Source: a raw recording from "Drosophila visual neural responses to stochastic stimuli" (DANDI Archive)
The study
The authors imaged neurons of the motion-detection circuit in the optic lobe of living fruit flies by two-photon microscopy during visual stimulation. They altered ion channel expression in single cell types to ask how the timing of inputs affects the speed tuning of motion detection. Tm3 neurons are excitatory medulla inputs to the direction-selective T4 cells, which respond to moving light edges.

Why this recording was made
It is one of many, from a female control fly with no manipulation listed; other flies in the set carry RNAi against the potassium channel slowpoke in Tm3. Tm3 axons express GCaMP6f, which brightens as calcium rises. There is one fluorescence panel, excited at 930 nm. The clip is an excerpt (raw frames 1425-2204 of 11369), with 4 raw frames averaged per movie frame: 195 frames, about 0.31 s apart, from 0 to 59.69 s. Times assume 13 Hz; the series header says 3 Hz, taken to be an error. Averaging hides faster changes. Contrast is fixed, with 1 px smoothing. Stored frames appear already motion-corrected, so jumps or black margins may occur; bleaching was not corrected. Horizontal stripes or uniform background flicker are probably stray stimulus light. The stimulus during the clip, the scale and the orientation are not recorded. The clip was not chosen for its content and may be uneventful.

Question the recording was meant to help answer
How does calcium in Tm3 axons vary over time in a control fly during a visual stimulus session?

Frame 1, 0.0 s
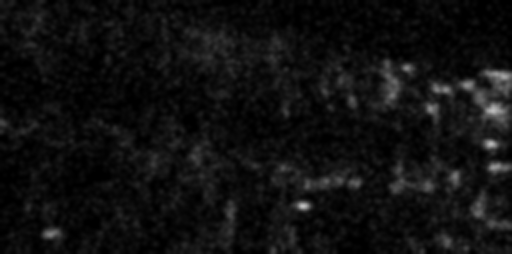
Tm3 neurons carry the "light has increased" signal through the fly's medulla, and here GCaMP6f reports calcium in their axons. From other work, photoreceptors drive L1 lamina cells, which hyperpolarise and release less glutamate when light brightens. This relieves inhibition through glutamate-gated chloride channels, with GABA receptors also contributing (PMC6845231), so Tm3 depolarises. Calcium then enters through voltage-gated channels, triggering acetylcholine release at boutons in the deep medulla, where T4 dendrites compare inputs with different delays from neighbouring points in space, and in the lobula. Potassium channels such as slowpoke help repolarise neurons and could shape how long each response lasts, so this control fly supplies the normal timing against which the knockdown is judged.

At this moment signal is concentrated in compact swellings, probably boutons, some strung along thin processes in two rough rows that may be separate layers or terminal arbors. A cluster cut off by the edge of the imaged area is bright, a few isolated swellings also stand out, and most of the remaining neuropil is barely above noise. A single frame cannot separate high calcium from strong indicator expression or a bouton lying squarely in the focal plane, so this is only a baseline. Activity will show as repeated rises and falls within the same boutons, shared by neighbours if a common light change drives them.

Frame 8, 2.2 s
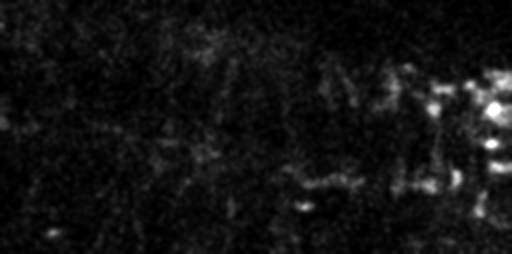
Calcium is rising in a group of neighbouring Tm3 axons, probably because this patch of the retinotopic map has just been driven by local brightening. The bouton cluster at the edge of the imaged area stays near baseline through 1.8 s, with only frame-to-frame flicker, and then nearly doubles by 2.2 s, when its largest bouton already saturates in part. Swellings beside it in both rows gain about 60-90% in the same step. A rise shared within about 0.3 s fits common input opening voltage-gated calcium channels in several terminals, though GCaMP6f and the averaging blur the true onset.

The isolated swellings farther away do not join in and fade slightly, and the beaded stretch of the lower row changes little, which argues against stray stimulus light or a whole-field gain change as the main cause. A small focus shift is less likely but not excluded.

A thin process intermittently links the two rows, favouring the idea that they are arbors of the same axons in different layers. Whether the calcium now falls will show if this is a transient.

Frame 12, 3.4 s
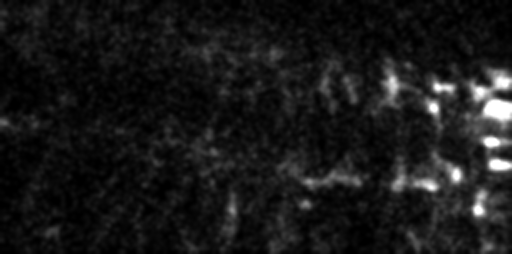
The Tm3 terminals undergo one short calcium transient and begin a larger one. In the edge cluster and the nearby boutons of both rows, calcium drops most of the way back by 2.5 s and stays low at 2.8 s. It climbs again at 3.1 s and passes its earlier level by 3.4 s, with the large edge bouton and both terminals below it now broadly saturated. The quick fall fits calcium channels closing as the axons repolarise, while pumps and buffers clear calcium. The second rise is probably another depolarisation by a brightening, though with the stimulus unrecorded, spontaneous activity remains possible. Rising together in both rows supports shared drive or arbors of the same axons. The beaded stretch farther in, steady at first, now joins at about one and a half times its baseline, so the drive reaches beyond the edge group.

The two isolated swellings fade with the dip at 2.5-2.8 s and only partly recover by 3.4 s, while a thin process near one of them emerges from 2.8 s. That could be separate activity, but a slight focus shift now looks more plausible than I suggested earlier, and may exaggerate some changes. A dip and recovery in the same boutons is still better explained by calcium, without excluding movement.

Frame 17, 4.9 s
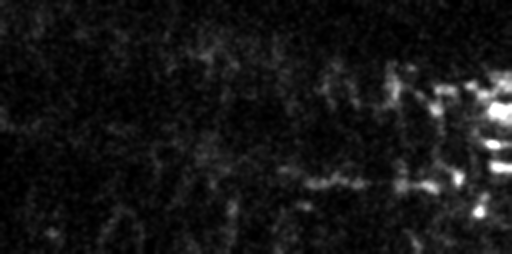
Tm3 axons at the edge of the imaged area hold calcium at a raised level instead of dropping back as they did at 2.5-2.8 s. Their brightest bouton stays saturated throughout, so its true time course is hidden. The less saturated boutons beside it dim by about 20-30% to 4.0 s, recover by 4.6 s and weaken again at 4.9 s, in the upper row as much as in the lower. This exceeds ordinary flicker, but the isolated swellings dim and recover in step, so small movements probably contribute and I would not count it as a third transient. A sustained plateau probably means calcium entry roughly balances extrusion. In other flies Tm3 responds only transiently to a light step held for 5 s (PMC6845231), so repeated inputs too close for GCaMP6f and the averaging to separate seem likelier than one maintained depolarisation.

The process joining an upper bouton to the lower row can be followed in several frames, strengthening the case that one axon supplies both. The beaded stretch farther in also stays about 45% above its starting level, so the raised calcium is strongest in the edge group without being confined to it.

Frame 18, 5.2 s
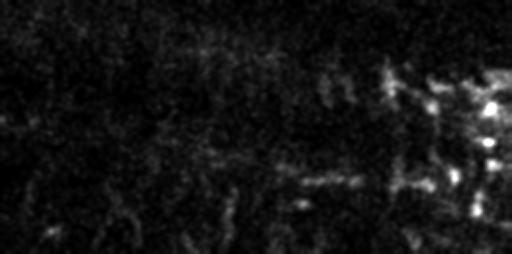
Calcium probably begins to fall in the brightest Tm3 terminals, although tissue movement contributes to this change. The large edge bouton shrinks from a broad saturated mass to a compact core, and the two terminals below it lose much of their outer extent. Boutons farther in keep much of their signal, as does the process joining the rows. If the fall is real, calcium entry has dropped below extrusion in the strongest terminals while their neighbours stay raised, which would fit axons at neighbouring map points following different light histories.

Against a purely calcium explanation, the whole arbor shifts slightly, an upper-row bouton changes outline, and fine processes far from the active patch become clearer. Together these suggest the focal plane moved, carrying parts of the edge terminals out of view. The plateau may therefore be ending, but one frame cannot establish that; a continued decline in the same boutons, with their outlines stable, would.

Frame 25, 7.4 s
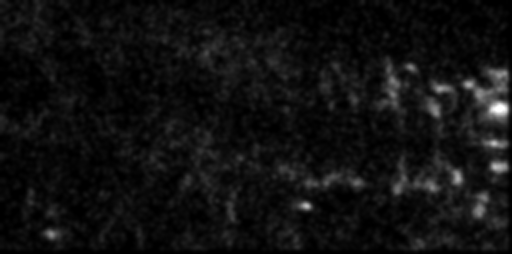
Calcium in the Tm3 terminals stays raised until about 6.8 s and then starts to fall. The large edge bouton is broad and saturated again by 5.5-5.8 s, with the terminals below it also recovering, so the dip at 5.2 s was not the end of the plateau and was probably mostly movement.

By 7.1 s, boutons in both rows dim together while largely keeping their outlines, and by 7.4 s most are weaker still. The brightest keeps a saturated core, which hides how far it has fallen. A shared decline over a few hundred milliseconds fits weakening excitatory drive, with calcium channels closing and extrusion overtaking entry. The two isolated swellings remain bright or strengthen, arguing against a uniform loss of signal.

A dark margin marks a motion-correction shift that starts along the lower border at 7.1 s and reaches the border beside the edge terminals at 7.4 s, so focus change may exaggerate both steps, particularly in the flattened edge terminal. The dimming of boutons well inside the field, away from that border, is the stronger evidence for a real calcium fall.

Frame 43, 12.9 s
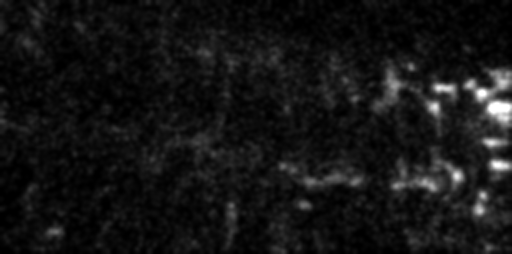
Calcium in the Tm3 terminals falls to a low level over about three seconds, then surges again. The large edge bouton loses its saturated core by 8.6 s and is only moderately bright from 10.2 to 12.0 s, with boutons in both rows dimming alongside it. This confirms that the plateau ended, and is too slow for GCaMP6f decay alone, so excitatory drive probably waned gradually or residual calcium cleared slowly.

Between 12.3 and 12.9 s the same boutons roughly double in place and the edge bouton saturates again. A rise faster than the preceding fall fits renewed depolarisation opening calcium channels, and the recovery rules out bleaching as the main cause of the dimming. The beaded stretch farther in, which had sunk back after the plateau, brightens again by about 40%, so the drive again reaches it more weakly.

The two isolated swellings dip at 12.3-12.6 s, as the surge begins, and only partly or just recover by 12.9 s. This argues against stray light, but with the motion-correction margin at 12.0-12.6 s it suggests that focus moved too. That is unlikely to explain so broad a rise.

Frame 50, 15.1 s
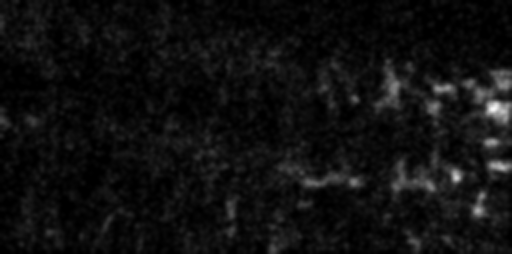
Calcium in the Tm3 terminals drops part of the way back from the surge within about 0.6 s, then lingers well above the earlier trough, so the peak is brief but the response is not over. The upper-row boutons and the large edge bouton lose much of their gain by 13.5 s, while the terminals below it decline more gradually, reaching their weakest at 15.1 s. The quick first phase fits repolarisation closing calcium channels. The slower tail probably reflects some continuing entry or slow clearance, since GCaMP6f alone should decay faster.

A slight recovery in the edge bouton and an upper-row bouton at 14.5-14.8 s is gone by 15.1 s and is too close to flicker and small movements to count as a new response.

The beaded stretch farther in also stays above its trough, by roughly a quarter, so it shares the lingering phase rather than only the peak. The two isolated swellings nearly vanish, through falling calcium or a focus shift.

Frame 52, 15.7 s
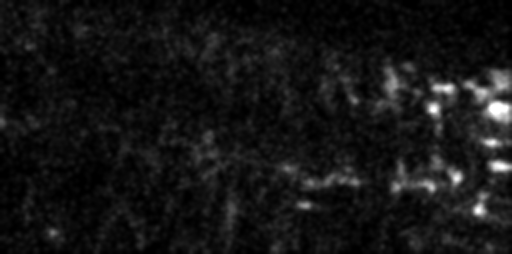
Calcium climbs again in the edge group of Tm3 terminals, probably because excitatory drive has returned and reopened calcium channels before the previous response had fully cleared. The large edge bouton, the two terminals below it and an upper-row bouton start brightening by 15.4 s. By 15.7 s the edge bouton has a broad saturated core and the upper-row bouton is compact and bright. The paired upper-row swelling and the lowest terminal brighten clearly only in the second step, but at this sampling that need not mean a later input.

The process below the upper-row bouton brightens too, while the beaded stretch farther in, still above its trough, gains little, so this step is strongest in the edge group.

The two isolated swellings reappear at 15.7 s, and the sharper bouton outlines then suggest that a focus shift enlarges the last step. The rise at 15.4 s, before those swellings return clearly, is the better evidence for calcium entry.

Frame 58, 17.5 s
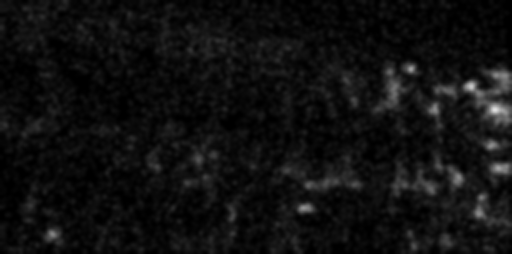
Calcium in the edge group of Tm3 terminals stays high for about a second after the latest rise, then falls, probably as excitatory drive weakens and extrusion overtakes entry. The large edge bouton remains bright through 16.9 s, then loses most of its saturated core by 17.2 s and dims further at 17.5 s. The terminals below it and boutons in both rows decline over the same two steps. This response therefore outlasts the brief surge at 12.9 s but is much shorter than the early plateau.

A dip at 16.3 s, strongest in the upper-row boutons, largely reverses by 16.6 s and comes with blurred outlines, so I would not call it a separate transient.

The two isolated swellings stay visible or strengthen as the edge group falls, arguing against a general signal loss. Two small upper-row swellings stand out at 17.5 s while their neighbours fade; a focus shift may explain this and exaggerate the last step. The shared dimming at 17.2 s is the stronger evidence for falling calcium.

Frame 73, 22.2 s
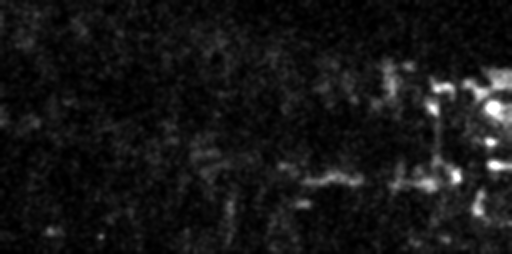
Calcium in the edge group of Tm3 terminals settles to a low level for nearly four seconds, then surges, probably because excitatory drive stays weak until a new depolarisation reopens calcium channels. The large edge bouton, the terminals below it and the boutons in both rows dim further by 17.8-18.5 s and only flicker through 21.5 s. By 22.2 s they have roughly doubled or more, with the edge bouton and the terminals below it saturating. This abrupt, nearly simultaneous onset fits a common drive better than calcium spreading between boutons, although the sampling could hide short delays.

The process joining an upper-row bouton to the lower row lights up along its length as boutons at both ends brighten, the clearest support yet for one axon supplying both rows. The beaded stretch farther in brightens by about 70%, more than at 12.9 s, so strong responses recruit it clearly.

The nearby isolated swelling is weaker than at 18.5-20.6 s, arguing against a general signal gain, although the dim background does lift slightly. Sharper outlines leave some focus contribution possible.

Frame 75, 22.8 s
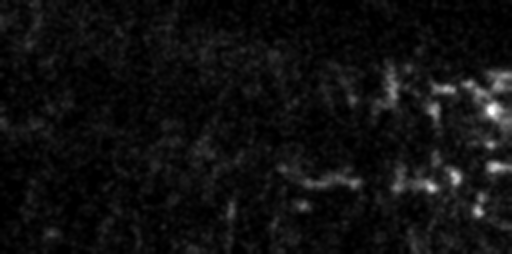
Calcium in the edge group of Tm3 terminals is already falling within about 0.6 s of the surge, probably because excitatory drive was brief and extrusion now exceeds entry. This resembles the short peak at 12.9 s more than the long early plateau. By 22.5 s the large edge bouton's saturated core has shrunk, and the two terminals below it and the boutons in both rows have dimmed. Most weaken again by 22.8 s, although the edge bouton keeps a small saturated core that hides its true decline.

The process joining the rows fades along its middle, leaving signal mainly near its ends. Thin processes can clear calcium quickly because they have much membrane for their volume, but this one may also have slipped from focus.

The beaded stretch farther in falls sharply at 22.5 s and stays down at 22.8 s, losing most of its gain along with the edge group. This strengthens the suggestion that strong responses recruit it, though movement in common could add to it.

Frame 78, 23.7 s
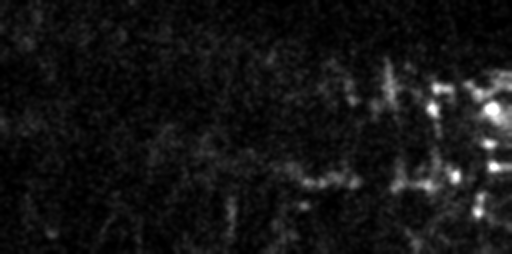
Calcium turns upward again in the edge group of Tm3 terminals before the previous response has fully cleared, probably because excitatory drive has returned and entry through voltage-gated channels again exceeds extrusion. The large edge bouton's saturated core broadens at 23.4 s and more at 23.7 s. The nearer terminal below it rises in two steps, at 23.1 and 23.7 s, while the lower one gains mainly at 23.7 s. This climb is more gradual than the 22.2 s surge, which could mean weaker or less synchronous drive.

The upper-row bouton above the connecting process brightens by 23.1 s, and the process becomes faintly traceable again with it. Its return alongside that bouton makes calcium a plausible cause of its earlier fading, though focus could still contribute. The lower-row bouton near its foot loses its bright core at 23.1 s and only partly recovers, while the compact one beside it brightens, so I cannot say which terminals share that axon.

The beaded stretch stays low until 23.4 s and then gains at 23.7 s, joining the larger last step. The nearest isolated swelling stays dim, so the gain is not uniform across the field.

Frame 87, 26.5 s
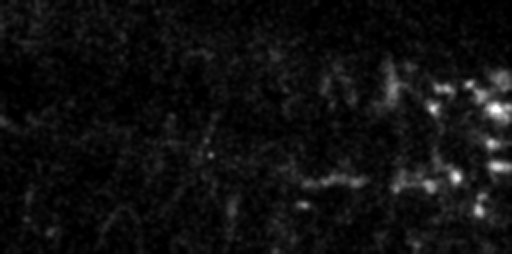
Calcium in the edge group of Tm3 terminals peaks near 24.0 s, at least as high as in the 22.2 s surge, and then comes down unevenly, probably because the renewed drive faded and extrusion overtook entry. At the peak, the large edge bouton and the two terminals below it saturate broadly, and the connecting process is traceable almost from row to row. By 24.6 s boutons in both rows have dimmed.

They brighten together at 24.9-25.2 s, almost to the earlier peak, but are weaker again by 25.5 s. This could be a brief second input, but the isolated swelling and a small upper-row swelling recover at the same time, so focus probably contributes. The connecting process is only slightly fainter in its middle than at 24.0 s, so this frame does not separate its calcium from that of the bouton above it.

From 25.5 to 26.5 s the terminals hold an intermediate level, with the edge bouton keeping a smaller saturated core, so clearance is incomplete. The beaded stretch brightens with the 24.0 s peak and then eases to a level still above its trough, following the edge group at smaller amplitude. The nearest isolated swelling rises and falls within this interval without a lasting change.

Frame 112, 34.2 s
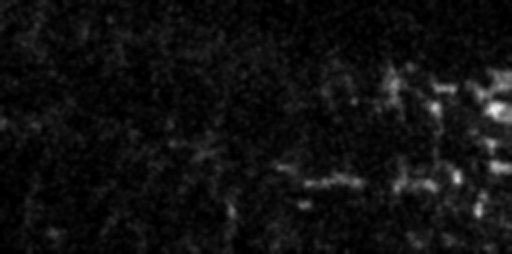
Calcium in the edge group of Tm3 terminals sinks over about five seconds, then rebounds, probably because excitatory drive stays weak until a new depolarisation reopens calcium channels. The large edge bouton loses its saturated core by 27.1 s and is near its dimmest at 31.1-32.0 s, along with the terminals below it and most boutons in both rows. From 32.3 s they brighten together, and the edge bouton saturates again by 32.6 s; by 34.2 s it has partly fallen, while the compact lower-row bouton holds its level. So slow a decline suggests drive waning or weak inputs slowing clearance, though brief transients could be missed.

The beaded stretch dims by 31.7 s and brightens by about a third with the rebound, so it shares some of this drive. The nearest isolated swelling stays fairly bright through the trough and dims from 32.3 s, with a brief return at 32.9 s, either from a different light history at its map point or from a focus shift. The connecting process is faintly traceable at 28.9 s, when its boutons are still above their trough, so its visibility there needs no focus change.

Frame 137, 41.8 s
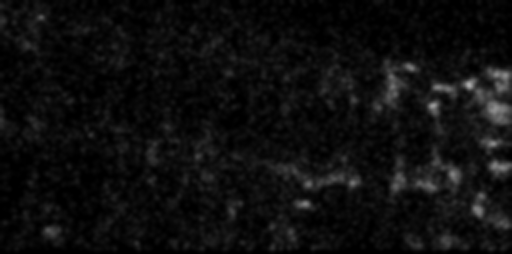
Calcium in the edge group of Tm3 terminals rises once more and then declines for about five seconds, probably because a renewed depolarisation opens calcium channels before drive wanes. From 34.5 to 35.7 s the large edge bouton saturates broadly, and the terminals below it and the compact lower-row bouton brighten too, so the partial fall at 34.2 s was only a pause. The edge bouton keeps a smaller saturated core at 36.6 s, loses it by 36.9 s, and the group is dimmest near 40.3-40.6 s. The slight gains in some boutons at 41.8 s are within flicker. Frames over a second apart could miss brief transients.

The beaded stretch is about 40% above its last trough at this peak and falls back by 40.3 s, with a short late gain at 38.5 s that the edge group does not share. It therefore follows this rise at smaller amplitude and not in perfect step. The nearest isolated swelling is brightest at 39.1-39.4 s as the edge group falls, arguing against bleaching or general signal loss.

At 39.4 s a second thin process faintly links the rows, farther in than the first. It probably belongs to a neighbouring Tm3 axon, fitting the medulla's columnar layout, and its appearance beside dim boutons suggests a focus shift.

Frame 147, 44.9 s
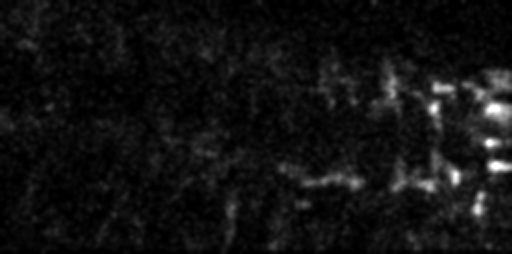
Calcium climbs again in the edge group of Tm3 terminals, over about two to three seconds rather than in one abrupt surge as at 22.2 s, probably because modest or repeated depolarisations add calcium faster than it is cleared. The large edge bouton and the compact lower-row bouton brighten by 42.5 s, ease at 42.8 s, then strengthen through 43.4 s. The upper-row bouton above the connecting process brightens clearly by 44.0 s. After a small dip at 44.3-44.6 s, the terminals below the edge bouton are brightest at 44.9 s and saturated in part. Both dips coincide with fading of the isolated swellings, so I would not count separate transients.

The rise is uneven: the beaded stretch gains little until 44.9 s, when it brightens by about a third, and some upper-row swellings nearest the edge do not gain, as expected if neighbouring axons receive different drive.

The two isolated swellings fade while a thin process farther in emerges, so a focus shift probably contributes. It may explain some of the bouton differences, but less readily the shared climb.

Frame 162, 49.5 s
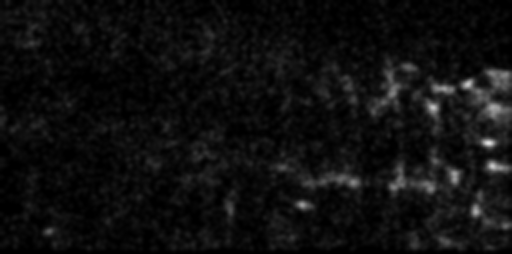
Calcium in the edge group of Tm3 terminals peaks near 45.8 s and then ebbs over about four seconds, probably because excitatory drive wanes and extrusion gradually overtakes entry. At the peak the large edge bouton saturates broadly and the elongated upper-row bouton is bright. By 46.5 s both have dimmed, along with the compact lower-row bouton; the isolated swellings drop in the same step, so movement adds to it. A partial rebound at 47.4-47.7 s, in the lower terminals of the edge group and the bouton above the connecting process but not in the large edge bouton, is too small to count as a new response there.

The beaded stretch does the opposite. It keeps rising after the edge group has passed its peak and reaches its own maximum at 48.3 s, about twice its quiet level and the brightest it has been, strongest at the end nearest the edge group. Calcium has probably risen later in this neighbouring axon, as expected if its map point is driven later.

The edge bouton has lost its saturated core by 48.0 s and is low at 49.5 s, while the lowest terminal below it stays brighter for longer. The nearest isolated swelling and a small upper-row swelling strengthen from 47.7 s, so slow focal movement may contribute, although it does not easily explain a record level in beads that usually follow the edge group.

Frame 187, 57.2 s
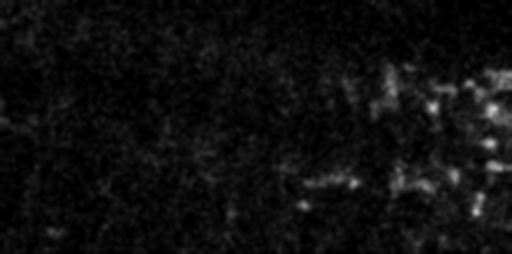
Calcium in the edge group of Tm3 terminals reaches a trough, climbs in steps over about five seconds and then drops, probably because successive depolarisations add calcium until drive weakens. The large edge bouton and both rows are dimmest near 51.4 s, so the decline continued past 49.5 s, though blurred outlines suggest focus contributes. The edge bouton and the compact lower-row bouton recover by 52.0 s and are bright by 53.5 s. The edge bouton eases at 54.5-54.8 s while the compact one regains its level. By 56.0-56.3 s the edge bouton and the two terminals below it saturate in part, and the upper-row bouton above the connecting process brightens with them. All are weaker at 57.2 s; slower sampling here could hide brief transients.

The beaded stretch, back down from its late peak, changes little during the first steps but brightens by about a third with the strongest one at 56.0-56.6 s. The nearest isolated swelling fades as the edge group climbs and returns as it falls. This repeated opposition suits either neighbouring axons with different light histories or slow focal movement, so bouton brightness alone cannot give response size.

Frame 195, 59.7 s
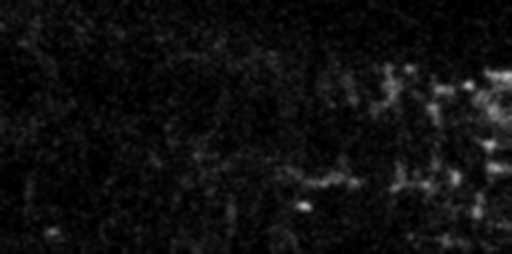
Calcium in the edge group of Tm3 terminals holds briefly at an intermediate level and then resumes its decline, probably because excitatory drive has weakened and extrusion now exceeds entry. The large edge bouton is slightly brighter at 57.8-58.2 s, and the terminals below it are strongest at 57.5-58.2 s, too small a gain to count as a new response. All three are weaker from 58.5 s, and the edge bouton is diffuse and without a bright core by 59.7 s. Boutons in both rows share the fall, losing about a third to two fifths of their signal between 58.2 and 59.1 s, and the compact lower-row one recovers most of it by 59.7 s. The decline is thus common to the group.

The connecting process is traceable from row to row at 58.2 and 58.5 s, while its boutons are moderately bright and then fading, so focus may partly govern its visibility. The nearest isolated swelling stays steady while the group falls and is brighter at 59.7 s, and the beaded stretch persists near its quiet level, arguing against bleaching or general signal loss.

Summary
Tm3 neurons relay brightening to T4 dendrites in the medulla and also send terminals to the lobula. From other work, brightening depolarises Tm3, calcium enters through voltage-gated channels and the boutons release acetylcholine. Here GCaMP6f shows terminals at the edge of the imaged area repeatedly gaining and losing calcium. They and both rows of boutons beside them roughly double from low to high state, while a beaded stretch farther in usually follows at about 40%, so the drive is graded across the arbor rather than confined to one group. The first rise comes at 2.2 s, and a larger one from 3.1 s is held until about 6.8 s, with brief dips. Calcium then sinks until 12.3 s, surges by 12.9 s, eases partly and rises again at 15.4-16.9 s. An abrupt surge at 22.2 s is followed by an equal or slightly larger peak near 24.0 s. Later rises start at 32.3 s (peak near 35 s), at about 42.2 s (peak 45.8 s) and, in steps, at 52.0-56.3 s. At 48.3 s the beaded stretch peaks on its own while the edge group falls. By 59.7 s the group is low again. Slow focal movement probably exaggerates some changes.

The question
The movie answers this partly. In this control fly, Tm3 axonal calcium varies repeatedly in many boutons together: it can double within about 0.3-0.6 s (2.2, 12.9, 22.2 s) or climb over several seconds (42-46, 52-56 s), stays raised for about four to five seconds with brief partial falls, and then sinks over one to several seconds (16.9-17.8, 6.8-10.2, 35.7-40.3 s). Recovery this late argues against bleaching as the cause of the falls. The response to light cannot be determined, because the stimulus is unrecorded; Tm3 gives only a transient response to a light step held for 5 s (PMC6845231), so the plateaus probably reflect repeated inputs. Averaging hides the fast kinetics slowpoke might shape, saturation hides peak sizes, and focus shifts confound amplitudes. With no knockdown fly here, the movie says nothing about slowpoke.

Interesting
1. Rises recur about every ten seconds, starting near 2, 12.5, 22, 32.5, 42 and 52 s, and averaging on a 10 s cycle captures about two thirds of the edge bouton's variation. Excerpts from three other control flies also recur at roughly ten seconds, strongly in one and more weakly in two. Tm3 is probably following a stimulus cycle; a slow internal rhythm or periodic movement is less likely to share one period across flies. Confidence is high in the recurrence, moderate in its cause. Aligning the full recording to the stimulus log and adding darkness trials would test it.

2. Both isolated swellings and two small upper-row swellings dim as the edge group brightens, about half a cycle out of step, although from one frame to the next they tend to change in the same direction. In one other control fly two separate neighbouring groups also alternate about half a cycle apart, as different light histories would produce. Here the swellings lie scattered among in-phase boutons, which suits focal movement as well; confidence is low. A calcium-insensitive red marker with volume imaging, plus receptive-field mapping, would separate these.

3. A process links the rows, clearest at 22.2 s, and brightens and fades roughly with its boutons, so one Tm3 axon may supply two layers almost synchronously. Confidence is moderate for the link, low for the synchrony. Single-cell labelling and faster imaging of both layers could show whether calcium clearance differs between them.

